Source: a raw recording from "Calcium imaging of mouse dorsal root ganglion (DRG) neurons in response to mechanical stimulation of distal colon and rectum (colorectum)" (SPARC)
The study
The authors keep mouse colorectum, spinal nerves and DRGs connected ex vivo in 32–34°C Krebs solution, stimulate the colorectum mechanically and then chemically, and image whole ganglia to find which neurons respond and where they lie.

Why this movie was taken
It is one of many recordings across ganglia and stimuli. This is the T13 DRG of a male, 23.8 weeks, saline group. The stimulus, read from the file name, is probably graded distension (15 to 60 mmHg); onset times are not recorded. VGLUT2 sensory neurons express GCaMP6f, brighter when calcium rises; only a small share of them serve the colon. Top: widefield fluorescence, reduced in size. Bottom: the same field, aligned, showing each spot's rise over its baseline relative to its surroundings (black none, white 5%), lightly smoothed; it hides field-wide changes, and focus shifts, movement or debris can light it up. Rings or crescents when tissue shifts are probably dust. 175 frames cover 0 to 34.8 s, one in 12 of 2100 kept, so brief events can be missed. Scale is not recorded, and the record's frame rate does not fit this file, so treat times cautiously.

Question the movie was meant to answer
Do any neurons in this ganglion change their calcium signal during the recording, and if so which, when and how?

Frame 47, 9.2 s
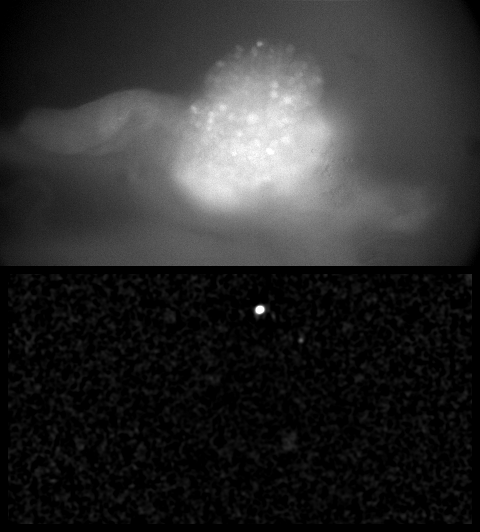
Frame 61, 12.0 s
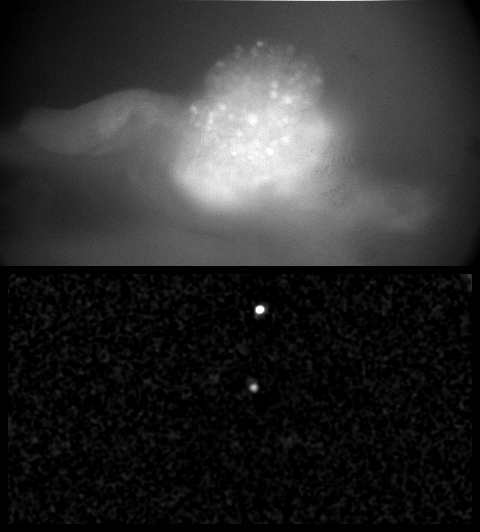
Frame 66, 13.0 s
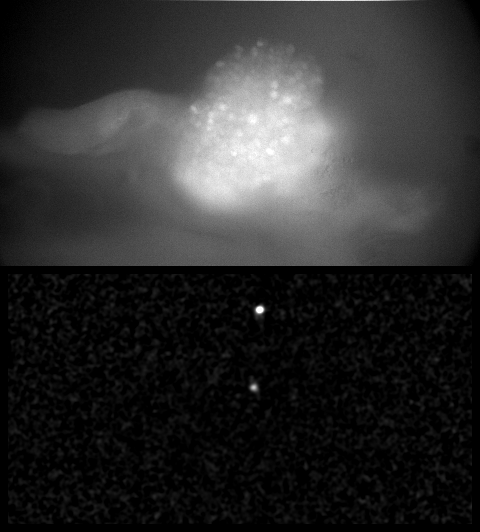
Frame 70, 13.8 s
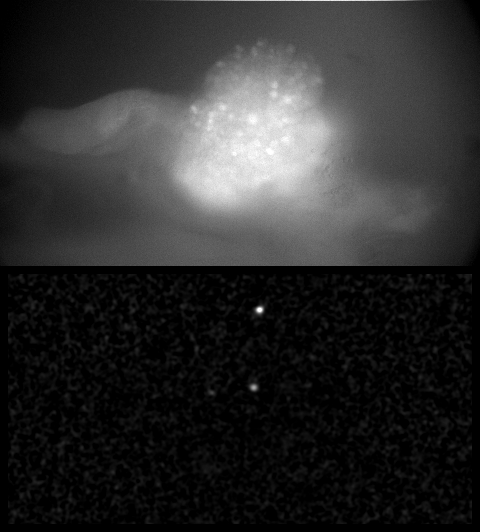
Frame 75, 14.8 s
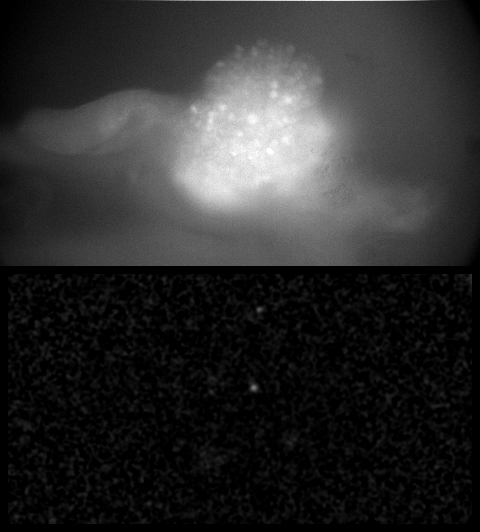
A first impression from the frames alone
The two most active neurons may alternate: deep-cell peaks fall in the troughs of the upper-edge cell. The frame-by-frame values in the notes give upper-edge peaks near 10.0, 11.6 and 12.8-13.2 s, with troughs near 11.0 and 12.6 s and a decline from 13.2 s. Deep-cell peaks come near 11.2, 12.4 and 14.0 s, close to each trough and to that decline. The notes treat the two cells as having separate time courses and do not mention this phase relation. Inference: one rhythmic drive could reach two receptive fields with a lag, for example a contraction or pressure wave moving along the gut. Interaction within the ganglion is possible but more speculative. Local-surround subtraction is an unlikely cause because the cells are far apart. There are only about three cycles, so chance is a real alternative.

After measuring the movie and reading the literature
Two nerve cells may take turns; not established
Two nerve cells in one mouse ganglion flicker during one probable bowel-stretch recording and their peaks roughly alternate for about three cycles, but the tests disagree on whether this beats chance, and it could not be repeated because one of the cells was active only in this recording.

The key tests of this claim cannot be run here: the same pair in a second trial, the full frame rate, and gut pressure. One of five T13 movies has both cells active. What remains is one pair, one trial and about three cycles.

The individual peaks are real. In unclipped, realigned fluorescence the upper-edge cell (U) peaks at 8.0, 9.2, 10.0, 11.6 and 12.8-13.2 s and the deep cell (D) at 11.2, 12.4 and 14.0 s. The main times hold in six of six measurement settings, and movement is at most 0.25 pixel. Because only one frame in 12 is available, faster firing could have been aliased into these slow waves; that is untested.

Whether the cells alternate is unclear. Two of three D peaks lie within 0.2 s of a U trough, one after and one before; the third meets only a decline. At zero lag the correlation is weak (r -0.21 to -0.27, p 0.20-0.30), and slightly positive once slow calcium decay is removed, where a simulated half-strength alternation gives -0.57. A quarter-strength relation could be missed.

Other measurements favour a relation. Allowing 0.2 s of slack, 9 of 18 combinations of window and transform reach p<=0.05 against unrelated stretches of D's activity, though 1 of 18 does against phase-randomised data and 0 of 6 in the window first reported. The longer windows that succeed include U's fall as D switches on, a single event. Rates of change correlate at +0.71 with D 0.6 s earlier, unusual by one null (p<0.005) and borderline by the other (0.05), as two 1.4 s rhythms near antiphase would produce. These tests are uncorrected, rest on 12-20 independent null windows, and use a window chosen after seeing the pattern.

Each cell can fluctuate without the other. D's site is active in four of four other T13 movies, and U's in none; in this movie D continues at 17.2, 20.2 and 23.0 s after U stops. Focal plane limits that comparison, since three of the four are Lyr2 movies. Among nine other jointly active pairs none shows clear zero-lag antiphase. D's small bumps may be one or a few spikes each, since the group reports about 1.3 s per single-spike transient; that is inference.

Chance overlap of two independent firing patterns is the best guess, at about 70%. A lagged gut rhythm gets about 15%: the published bath lists no nifedipine, but no contraction was recorded. Inhibition within ganglia is published but untested here. The nearest paper opened, PMC7991386, describes no phase relation between cells in the parts read.

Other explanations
1) One rhythmic gut drive reaching two receptive fields with a lag (about 15%). For: the near-1.4 s pattern in the derivative test; the published bath lists no nifedipine, unlike the 2019 bath, so contraction was possible if this recording used it. Against: p depends on window, transform and null (1 of 18 by the phase null); no pressure or gut record; untested in a second trial.
2) A shared pressure step recruiting cells of different threshold (about 8%). D starts about 4 s after U; the paper used 5-s steps. U falling as D starts would add one apparent antiphase event. Onset times are missing and the frame rate is uncertain (50 or 60/s). Untested.
3) Analysis artefact (about 5%). Clipping flattens U in the display panel, but times are the same in raw soma traces and with global background; motion is under 0.25 px. Keeping 1 frame in 12 without access to the rest could alias activity faster than about 2.5 Hz into slow waves; the paper says distension spikes are often above 2 Hz. I could not test this, so the ~1.4 s waves themselves may be partly a sampling product.
4) Interaction inside the ganglion (about 2%). GABA-related inhibition in DRG is published; no data here address it, and D behaves similarly with U silent.

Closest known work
Nearest: PMC7991386 (opened): same preparation, indicator and stimuli; classifies single neurons, no phase relation between neurons in the parts read. PMC6513768 (opened, methods and part of results): earlier L5-S1 version with nifedipine; same difference. PMC3791392 (opened, passages): endings of spinal afferents in stretched mouse colon fire in synchrony along one axon, mean interval 2.8 s, shortest 1.4 s, muscle paralysed; similar slow firing without contraction, but no comparison of two cells in the parts read. PMC10549771 (opened, passages): tonic inhibition by parvalbumin neurons within DRG, not cycle-by-cycle alternation. PMC5409786 (abstract only): GABA signalling in sensory ganglia. PMC5739434 (abstract only): rat bladder afferent spiking related to transient contractions. Left as new: only an unestablished out-of-step pattern between two cells in one trial.

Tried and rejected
- Using the display panel for U: rejected, clipped.
- Treating Lyr2_2 as the simultaneous second focal plane (the microscope records two at once): rejected, because D-site bursts come at other times (13.0, 16.0, 19.2, 23.6 s) and frame-to-frame brightness does not match (r=0.08). The slow trend does match (r=0.92), perhaps from the same timed protocol (inference).
- My first draft's statements that no antiphase exists and that lag tests are ordinary: withdrawn. They relied on zero lag and deconvolution; checks show mixed results when 0.2 s tolerance or undeconvolved traces are used.
- The label 'not real' means that alternation above chance was not established and chance is the best guess; it is not a demonstration of absence.

